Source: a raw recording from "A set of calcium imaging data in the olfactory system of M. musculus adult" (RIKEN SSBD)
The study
In vivo two-photon GCaMP imaging of the adult mouse olfactory system, from sensory neurons to mitral/tufted cells, compares activity during nasal airflow and during odors at several dilutions.

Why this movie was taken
It is one recording of a series pairing periodic with continuous airflow; this one is periodic, one artificial sniff per 0.6 s (inferred). The target is olfactory bulb mitral/tufted cells, probably dendrites in glomeruli (inferred). The odor is benzaldehyde 1:10000 (inferred from the file label). GCaMP variant and genotype are not given. Both panels show the same 509 x 24 µm strip, 0.66 µm per pixel. Top: gray fluorescence, fixed contrast, lightly smoothed. Bottom: dF/F against the mean of 41-46 s, blurred 4 µm: black no change, red +30%, yellow +80%, white +150% or more, blue -25%, cyan -50%. 188 frames, 0.106 s apart, each the mean of 3 scans, cover 41.0-60.8 s of 315 s. Stimulus times were not recorded; the first of six odor presentations is inferred at about 48 s from other trials. No breathing trace; no motion or bleaching correction.

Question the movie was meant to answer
Does fluorescence along the strip change with the periodic airflow or around the inferred odor time, and if so where, when and in which direction?

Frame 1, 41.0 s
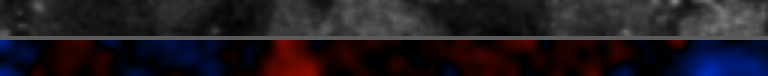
The strip probably crosses several glomeruli in the olfactory bulb, where sensory axons carrying the same odorant receptor converge on the apical dendritic tufts of mitral and tufted cells. Sensory axons release glutamate onto these tufts and depolarise them; calcium enters and GCaMP brightens. Periglomerular and short-axon cells inhibit the same circuit, so a glomerulus can be driven up or held down. In other studies airflow alone can pace the bulb, because sensory neurons respond to mechanical stimuli as well as to odorants [PMC12506969]. Here, an artificial sniff every 0.6 s supplies that rhythm, and dilute benzaldehyde is expected near 48 s.

Before the odor, the tufts are not uniformly at rest. GCaMP fluorescence forms brighter patches tens of micrometres to about 100 µm wide, separated by dim gaps, as expected of neuropil-filled glomeruli. The patch left of the middle averages about 10% above its own 41-46 s mean, while the patch at one end averages about 9% below, and most tissue is within 5% of its mean. Neighbouring glomeruli thus seem to be at different calcium levels, perhaps different phases of the sniff cycle. One frame cannot separate that from spontaneous activity or slight tissue motion, and low here need not mean inhibited.

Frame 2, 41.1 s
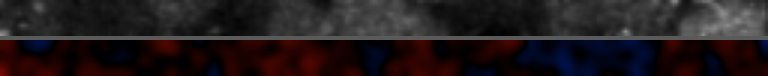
The tufts do not hold the uneven calcium pattern seen a tenth of a second ago. The end glomerulus recovers from about 9% below its mean to just above it, while the left-of-middle patch eases only from about 10% to 6% above its mean. Between them, the patch beside the end one goes from slightly above its mean to about 3% below.

A recovery this quick could reflect calcium entering tufts as a sniff excites them, and the left-of-middle patch's small fall is within what GCaMP decay allows. Small bright structures within the end patch brighten along with the neuropil around them and stay in place to within about 0.2 µm, so sideways drift is not the cause; a slight focus shift is not excluded.

Glomeruli at different phases of one sniff cycle would behave this way, but a single transition is weak evidence. A sniff-driven response would have to recur in the same patches about every 0.6 s.

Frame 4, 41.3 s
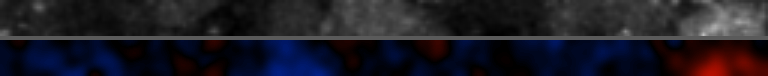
The glomerulus-like patch at the end of the strip probably receives a brief burst of excitatory input. Its tufts, near their mean at 41.1 s, average about 15% above it at 41.2 s, nearly 30% at the brightest point, and have begun to dim by 41.3 s. The rise is strongest along one side of the patch, where a small bright structure and the surrounding neuropil brighten while staying in place. That argues against sideways drift and for calcium entry, although a focus shift could still brighten part of a patch.

The other tufts do not join in. The left-of-middle patch slips from about 6% above its mean to about 8% below it, as do several areas more weakly, and the patch beside the end one dips about 7% just as its neighbour peaks. This could be calcium clearing after an earlier sniff, lateral inhibition or a small axial movement.

The opposite changes support the idea that neighbouring glomeruli differ in calcium phase. If sniffs drive the end patch, it should peak again near 41.8 s.

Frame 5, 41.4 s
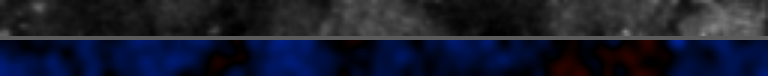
The end glomerulus leaves its brief high phase. Its tufts drop from about 10% above their mean to about 6% below it in a tenth of a second. That is fast for GCaMP, whose variant is not known here, so a small axial movement may add to the fall. Yet the fine structures inside the patch dim where they are, and the tissue shifts by only about 0.2 µm, so nothing seen requires movement to explain the whole flash.

Much of the remaining neuropil also sits about 5-9% below its mean, including the far left, the left rounded and the left-of-middle patches and dim tissue right of the middle. Tufts across several glomeruli could share a low-calcium phase between sniffs, although axial movement could produce the same widespread dip. The glomerulus-like patch beside the end one is the exception, rising from about 7% below its mean at 41.2 s to slightly above it. That is too weak to call a response on its own; repetition at the 0.6 s sniff interval remains the test.

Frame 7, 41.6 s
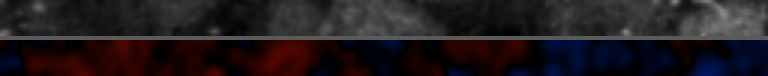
Tufts in the patch left of the middle rise in a way that suits calcium entry. From about 9% below their mean they reach about 5% above it by 41.5 s and 7% at 41.6 s, when weaker increases spread through much of the neuropil toward the far left. A fast rise that persists fits GCaMP, and sniff-driven glutamate release could produce it. However, dim tissue right of the middle also rises slightly, so a shared focus change remains possible.

The end glomerulus runs behind it. Its tufts dip to about 12% below their mean at 41.5 s, then largely recover, much as they did after 41.0 s. A curved process in that glomerulus brightens in place with the neuropil during this recovery, as an active dendrite would. The two dips lie about 0.5 s apart, close to the sniff interval, and again the end glomerulus lags the left-of-middle patch by roughly a tenth of a second. Repetition alone cannot establish a neural response, because airflow pulses could also move tissue.

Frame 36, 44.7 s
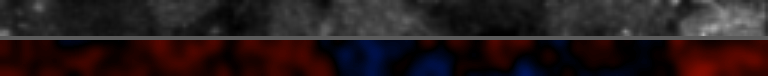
The tufts have not moved to a new calcium level since 41.6 s. They keep cycling around their means in step with the artificial sniff, one cycle per 0.60 s on average. Between 44.1 and 44.7 s the end glomerulus goes from about 11% above its mean to 14% below it and back again.

Glomeruli keep fixed positions in the cycle. The left-of-middle patch peaks first, the left rounded and end glomeruli about a tenth of a second later, and the patch beside the end one is low when the end glomerulus is high. The middle patch wanders by about 5% without following the sniff. In other work, airflow alone drives mitral/tufted cells at glomerulus-specific phases [PMC12506969], which fits.

The same tissue imaged under continuous airflow lacks this rhythm, so heartbeat and breathing are unlikely sources. The curved process dims and brightens with its glomerulus without changing outline, and tissue shifts stay near 0.15 µm. Airflow-driven calcium therefore fits better than movement, although pressure pulses could still shift tissue slightly in depth.

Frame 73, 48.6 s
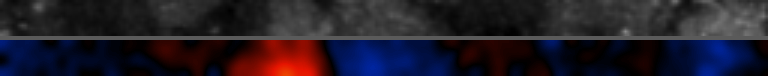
Tufts in the glomerulus-like patch left of the middle probably receive a strong excitatory volley, the first that exceeds the sniff rhythm. Through 48.3 s the patches keep their 0.6 s cycle, with the left-of-middle patch reaching about 10% above its mean near 48.2 s; since about 46.7 s the end glomerulus has also drifted some 8% low. Then the left-of-middle GCaMP signal jumps from about 9% below its mean to 23% above it, nearly 40% at its brightest, in a tenth of a second. Nearby small bright structures stay in place. Timing just after the inferred 48 s onset fits benzaldehyde activating receptors that feed this glomerulus, with glutamate release then driving calcium into the tufts.

Other glomeruli have not yet joined. The end glomerulus sits about 8% low, as it does at this point of every sniff. The adjacent middle patch falls to about 11% below its mean; because it did not follow the sniff before, this dip is probably part of the odor response, through lateral inhibition or loss of excitation. The jump rests on one frame; a calcium response should persist beyond it.

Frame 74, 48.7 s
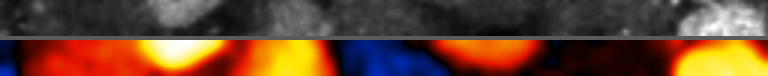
Mitral/tufted dendrites in several glomeruli are now strongly excited together, the pattern expected when an odor activates several receptor types. A rounded glomerulus on the left, barely above its mean at 48.6 s, reaches about +140% within a tenth of a second, with its core beyond the +150% limit. The left-of-middle patch climbs further to about +75%, the end glomerulus swings from below its mean to about +85%, a dimmer patch right of the middle reaches about +50%, and far-left neuropil about +33%.

These rises far exceed the roughly 10-15% pre-odor cycles and fill compact, sharply bounded areas, so calcium entry fits better than axial movement. The same patches respond at nearly the same time when this tissue is given benzaldehyde under continuous airflow, and there too the left-of-middle patch leads. Glomeruli commonly differ in latency within a sniff. The far-left region has its own sharp outer edge, so it is probably a weaker responder rather than scattered light.

The middle patch stays about 11% below its mean, so activation is selective; lateral inhibition is possible but unproven.

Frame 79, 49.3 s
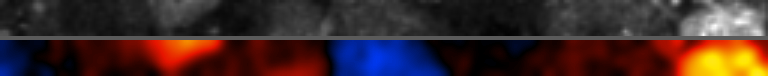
The excited tufts are now clearing calcium, each glomerulus on its own schedule, which strengthens the case for a neural response. The left-of-middle patch, first to rise, is already dimming by 48.8 s and falls from about +75% to 5-10% by 49.3 s. The dim patch right of the middle holds near +50% until 48.8 s, then returns to its mean by about 49.2 s. The left rounded glomerulus peaks around 48.8 s and declines to roughly +40%. The end glomerulus stays near +140% or above until 49.0 s and remains near +65%, probably because its input is stronger or lasts longer. The far-left neuropil loses most of its signal while the left rounded glomerulus is still bright, so it is a separate response and not scattered light. Once falling, most patches halve every 0.1-0.2 s.

The middle patch moves the other way, deepening to nearly 20% below its mean. It does the same under continuous airflow, where the sniff rhythm is absent, so a focus change is an unlikely cause. Lateral inhibition could produce it, but in other work suppressed mitral/tufted calcium usually accompanies reduced glutamate input [PMC8059884]. No clear second volley has appeared 0.6 s after the first.

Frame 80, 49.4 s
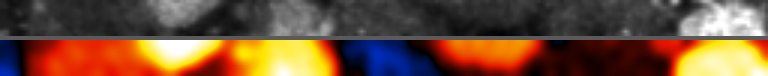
The same mitral/tufted tufts are excited again, probably by the next artificial sniff. In a tenth of a second the left rounded glomerulus jumps from about +40% to beyond +140%, the left-of-middle patch from about 10% to beyond +100%, the dim patch right of the middle from its mean to about +53%, the far left from about 5% to +37%, and the end glomerulus from about +65% to above +110%. This volley rises about 0.65 s after the first, within a frame of the 0.6 s sniff interval.

Each inhalation may carry benzaldehyde to the epithelium and synchronise the sensory axons. However, the same tissue under continuous airflow also gives a second volley, 0.70-0.77 s after its first, so a pulsed odor supply or a rhythm within the bulb could set the pair, with the sniff adjusting its timing.

Patches that had cleared their calcium start afresh, while the end glomerulus builds on what remained. The left-of-middle patch exceeds its first peak, and a small round structure beside it, possibly a juxtaglomerular cell, now reaches +75% after only about +27% before. Odor concentration may still be rising. The middle patch remains about 11% below its mean, so the selectivity repeats, but inhibition is still unproven.

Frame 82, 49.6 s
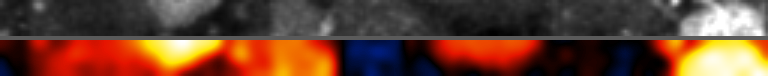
The second volley crests and begins to clear, and the mitral/tufted tufts keep the order seen in the first. Those left of the middle peak earliest, already falling from above +100% at 49.4 s to roughly +50% by 49.6 s. The dim patch right of the middle rises slightly at 49.5 s before dropping to about +40%. The left rounded glomerulus stays near or beyond +140% until 49.5 s, then eases to about +120%. The end glomerulus is slowest, still rising to about +140% at 49.5 s and holding near +120%. Repeated timing suggests each glomerulus has its own latency and duration, perhaps set by receptor sensitivity and local inhibition, although two sniffs are few.

The middle patch's dip shrinks to about 7% below its mean while its neighbours are at their brightest. Lateral inhibition scaled to neighbouring activity would be expected to deepen it instead. Light scattered from bright neighbours may partly fill the dip, or the suppression may be fading on its own slow course; its fine texture does not become clearer, so a focus shift is not the likely cause.

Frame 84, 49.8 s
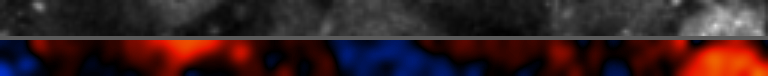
The mitral/tufted tufts are now between sniffs, clearing calcium together as sensory input probably falls away and local inhibition curbs further release. From 49.6 to 49.8 s the left-of-middle patch drops from about +50% to near its mean, the patch right of the middle from +38% to under +10%, the left rounded glomerulus from roughly +120% to about +35%, and the end glomerulus from about +120% to +33%.

The end glomerulus loses most of its signal in 0.2 s, faster than after the first volley, so my idea that it reliably receives longer input, with a fixed duration, looks wrong. The fall is steep, halving about every 0.1 s, but it is similar in every patch and similar in the continuous-airflow recording, where this clearance follows the same course. Real calcium clearance with a fast indicator therefore explains it without axial movement.

The middle patch stays about 7% low, its dip spreading into adjoining neuropil as its neighbours quieten. It thus does not simply mirror their activity, leaving inhibition unproven.

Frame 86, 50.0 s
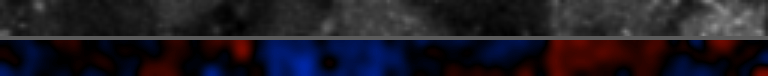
The mitral/tufted tufts finish clearing the second volley's calcium and reach the trough between sniffs, probably because sensory glutamate release has stopped. The end glomerulus falls from about +33% to roughly +12% at 49.9 s and its mean by 50.0 s. The left rounded glomerulus eases from about +34% to near its mean. After the first volley the end glomerulus still held about +65%, so the residual calcium I described at 49.4 s does not accumulate steadily; a third volley would start almost afresh.

The left-of-middle patch overshoots to about 10% below its mean, joining the middle patch's persistent dip, just when its sniff-paced peak is due. Post-excitatory inhibition could hold it down, as could a pause in airflow-driven input. The patch beside the end glomerulus brightens to about 10% near 49.9 s, the point in the cycle where it peaked before the odor, so it has kept its sniff rhythm and not joined the odor response. A third volley is due about now but has not appeared.

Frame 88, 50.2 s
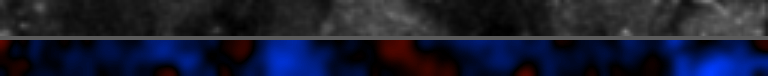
The mitral/tufted tufts do not fire an expected third volley. By 50.2 s, about 0.8 s after the second one, the previously responsive patches have fallen further. The left rounded glomerulus goes from about its mean to 8% below it, the left-of-middle patch deepens to about 15% below, and the end glomerulus drops to about 13% below. Two volleys and no third are also what this tissue gives under continuous airflow, so a missed sniff need not be the cause; the odor pulse may have ended, or receptor adaptation or presynaptic inhibition of the axons may have weakened the drive.

The left-of-middle patch has stayed low for three frames, deeper than its pre-odor dips, and it goes low after its volleys under continuous airflow as well. Post-excitatory inhibition is therefore more plausible than tissue movement. The end glomerulus's dip so far only matches its pre-odor swings.

The middle patch returns to near its mean as its neighbours fall quiet, as release from lateral inhibition would predict, though it may simply be recovering on its own schedule.

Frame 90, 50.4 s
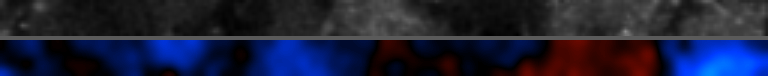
The mitral/tufted tufts that answered the first two sniffs now look suppressed rather than merely unstimulated. The end glomerulus sinks over two frames to about 25% below its mean, 35% at its lowest point, now beyond its pre-odor swings. Its curved process stays visible, which argues against focus loss as the sole cause. The left rounded glomerulus slips to about 18% below and the left-of-middle patch to about 16% below. The left rounded and left-of-middle patches undershoot by 11-13% under continuous airflow too, so movement paced by sniffs cannot explain it; the end glomerulus dips less there, about 7%. Periglomerular inhibition, or loss of a tonic airflow-driven calcium level through receptor adaptation, could produce this. About 1 s after the second volley, no third has appeared.

The patch beside the end glomerulus does the reverse, rising to about 8% above its mean up to a sharp shared border. This is the moment it peaks in each sniff cycle, so its rise is probably continued airflow drive and not disinhibition. The middle patch stays near its mean.

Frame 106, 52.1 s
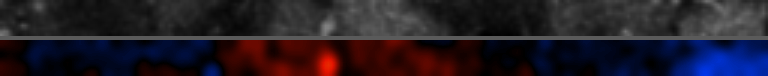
The mitral/tufted tufts no longer respond together, and the glomeruli have settled into different states. The left-of-middle patch has escaped its low state and is entering a slow, delayed excitation. Its sniff-paced peaks grow from about 5% near 50.7 s to about 25% near 51.3 s and 30% near 51.9 s, falling to about 9% by 52.1 s as the cycle turns. Small structures beside it and at its border, possibly juxtaglomerular cell bodies, rise too, by about 25-35%, and the patch right of the middle by about 10%. The same tissue under continuous airflow shows this slow rise smoothly, without the sniff ripple. Lingering benzaldehyde, slower inputs or release from inhibition could drive it, with airflow modulating it here.

The end glomerulus stays below its mean, cycling between about 25% and 7% low, whereas before odor it swung to both sides. Its curved process remains visible, so suppression or weaker airflow drive is plausible. Because this dip is much shallower under continuous airflow, a slow focus change may deepen it.

The left rounded glomerulus climbs back to its mean at its sniff peaks. The patch beside the end one simply cycles around its mean, so disinhibition remains unsupported.

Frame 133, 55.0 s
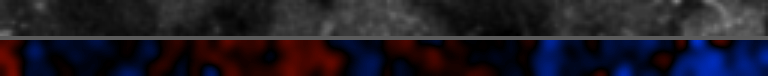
The mitral/tufted tufts are returning to their pre-odor sniff rhythm, so the synchronised benzaldehyde response is over, while the slow excitation left of the middle fades. Its sniff-paced peaks fall from about 30% near 52.4 s to about 18% by 54.8 s: from 14-18% near 54.2 s it drops just below its mean at 54.6 s, then regains 18%. The middle patch does not follow these cycles in either direction. The small bright structure at the border has lost more than half of its excess.

From 52.4 to 52.7 s the whole tissue jerks, which is not neural. Bright structures from another depth appear for a few frames, the image shifts by 2 µm or more, and it settles about 1 µm from its earlier position. The ordinary sniff cycles show nothing like this, which supports reading them as calcium.

The end glomerulus cycles mostly below its mean, briefly reaching 3% above it at 54.3 s before sinking to about 15% below. Weaker airflow drive or intermittent inhibition is possible, but after the jerk a lasting change of position or depth may account for part of its low level.

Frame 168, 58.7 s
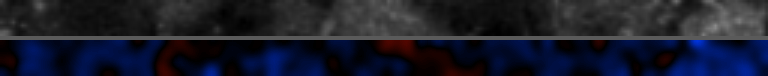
The mitral/tufted tufts keep close to their pre-odor rhythm, and the end glomerulus again swings to both sides of its mean. It goes from about 5% above its mean at 58.0 s to 11% below at 58.3 s, back to 6% above at 58.5 s and down again by 58.7 s, a swing somewhat smaller than before benzaldehyde. Recovery from receptor adaptation or inhibition would fit, but so would a slow position change that is partly reversing. The left-of-middle patch still peaks about 10-17% above its mean each sniff, with its slow excess now small.

These swings follow the artificial sniff. Although this one end-glomerulus cycle lasts about 0.4 s, peaks across the patches average 0.6 s apart, each glomerulus keeps its pre-odor place in the cycle, and the neighbouring patch is high as the end glomerulus is low. Fine processes brighten and dim in place without changing outline, so airflow-driven calcium remains the better explanation, with a small axial component possible.

No synchronised volley has returned. A small spot at the end glomerulus's border stays about 25% low throughout, as expected after the tissue's lasting displacement.

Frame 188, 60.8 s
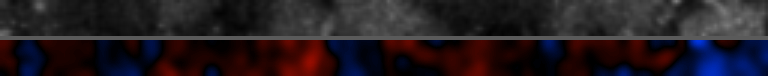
The mitral/tufted tufts end the recording in their pre-odor regime, cycling around their means with no lasting synchronised benzaldehyde response. Within one cycle, the left-of-middle patch is about 10% high at 60.2-60.3 s, the left rounded and end glomeruli peak near 10% at 60.4 s, and the end glomerulus's neighbour is high by 60.6-60.7 s. The left-of-middle patch then regains about 10% at 60.8 s. The middle patch is also about 10% high at 60.6 s, but it has no consistent place in the cycle.

This is the same order as before the odor, as expected if airflow pulses excite each glomerulus with its own latency. The end glomerulus falls to about 16% below its mean within 0.3 s, fast for GCaMP, so slight axial movement may contribute. Its fine processes dim in place and keep their outlines, and the rhythm is absent under continuous airflow, so movement need not dominate.

Only the two volleys near 48.7 and 49.4 s rise far above this background. They support selective odor excitation in one trial. Airflow-driven calcium is now the better explanation for the small cycles, while lateral inhibition remains unproven.

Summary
Sensory axons release glutamate onto mitral/tufted dendrites in glomeruli; calcium enters and GCaMP brightens. From 41 to 48 s, probable glomeruli cycled once per 0.60 s, the sniff interval, by about 3-11% either side of their means. Each kept its own phase: the left-of-middle patch first, the left rounded and end glomeruli about 0.1 s later, the end glomerulus's neighbour opposite. The same tissue under continuous airflow lacks this rhythm, so airflow pulses drive it, probably through mechanosensitive sensory neurons [PMC12506969].

At 48.6-48.7 s five regions rose strongly, two beyond +150% in places; a second volley followed about 0.65 s later. The middle patch fell, so excitation was selective. By 50.0 s most calcium had cleared, and no third volley came. Responsive glomeruli then undershot by 15-25%. The left-of-middle patch next developed a slow excitation peaking near 52 s at about +30%, rippled by sniffs. The end glomerulus, already drifting low from about 46.7 s, stayed mostly low until about 56 s. A tissue jerk at 52.4-52.7 s left the image about 1 µm displaced.

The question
Largely answered. Around the inferred odor time the far-left, left rounded, left-of-middle, right-of-middle and end regions rise from 48.6-48.7 s and again from about 49.3 s, while the middle patch falls 7-18%. Benzaldehyde is the likely cause, though onset was not recorded. The continuous-airflow trial gives the same pattern, with volleys about 0.74 s apart, so two volleys do not require sniff pulses.

For periodic airflow the answer is also yes: most glomeruli fluctuate both ways at 0.60 s before and after odor; the middle patch does not. Structures brighten in place with little sideways shift, which favors calcium. Nasal pressure pulses can reach the cranium [PMC12506969], so slight axial movement is not excluded.

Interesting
1. Neighbouring glomeruli hold opposite sniff phases. Different receptor sensitivity to airflow or local inhibition could set them; confidence is moderate that this is calcium. A calcium-insensitive red marker would exclude movement, and imaging sensory axons in the same glomeruli would show whether phase is inherited.

2. Only two volleys occur in both airflow conditions. The odor pulse may have ended, or adaptation or presynaptic inhibition may have silenced the input. I am confident of the missing third volley, not its cause. Recording valve timing and odor concentration while imaging axons and dendrites in separate colors would distinguish these.

3. The middle patch dips for about 1.5 s from odor onset in both trials. Lateral inhibition could do this, but in other work suppressed mitral/tufted calcium usually accompanies reduced glutamate [PMC8059884]. Confidence is moderate for suppression, low for its cause. Glutamate and calcium imaging together, with short-axon cells silenced, would test it.

4. Undershoot then slow excitation left of the middle repeats under continuous airflow, so it is probably neural. Rebound from inhibition or lingering odor could cause it; blocking GABA receptors would test the first.

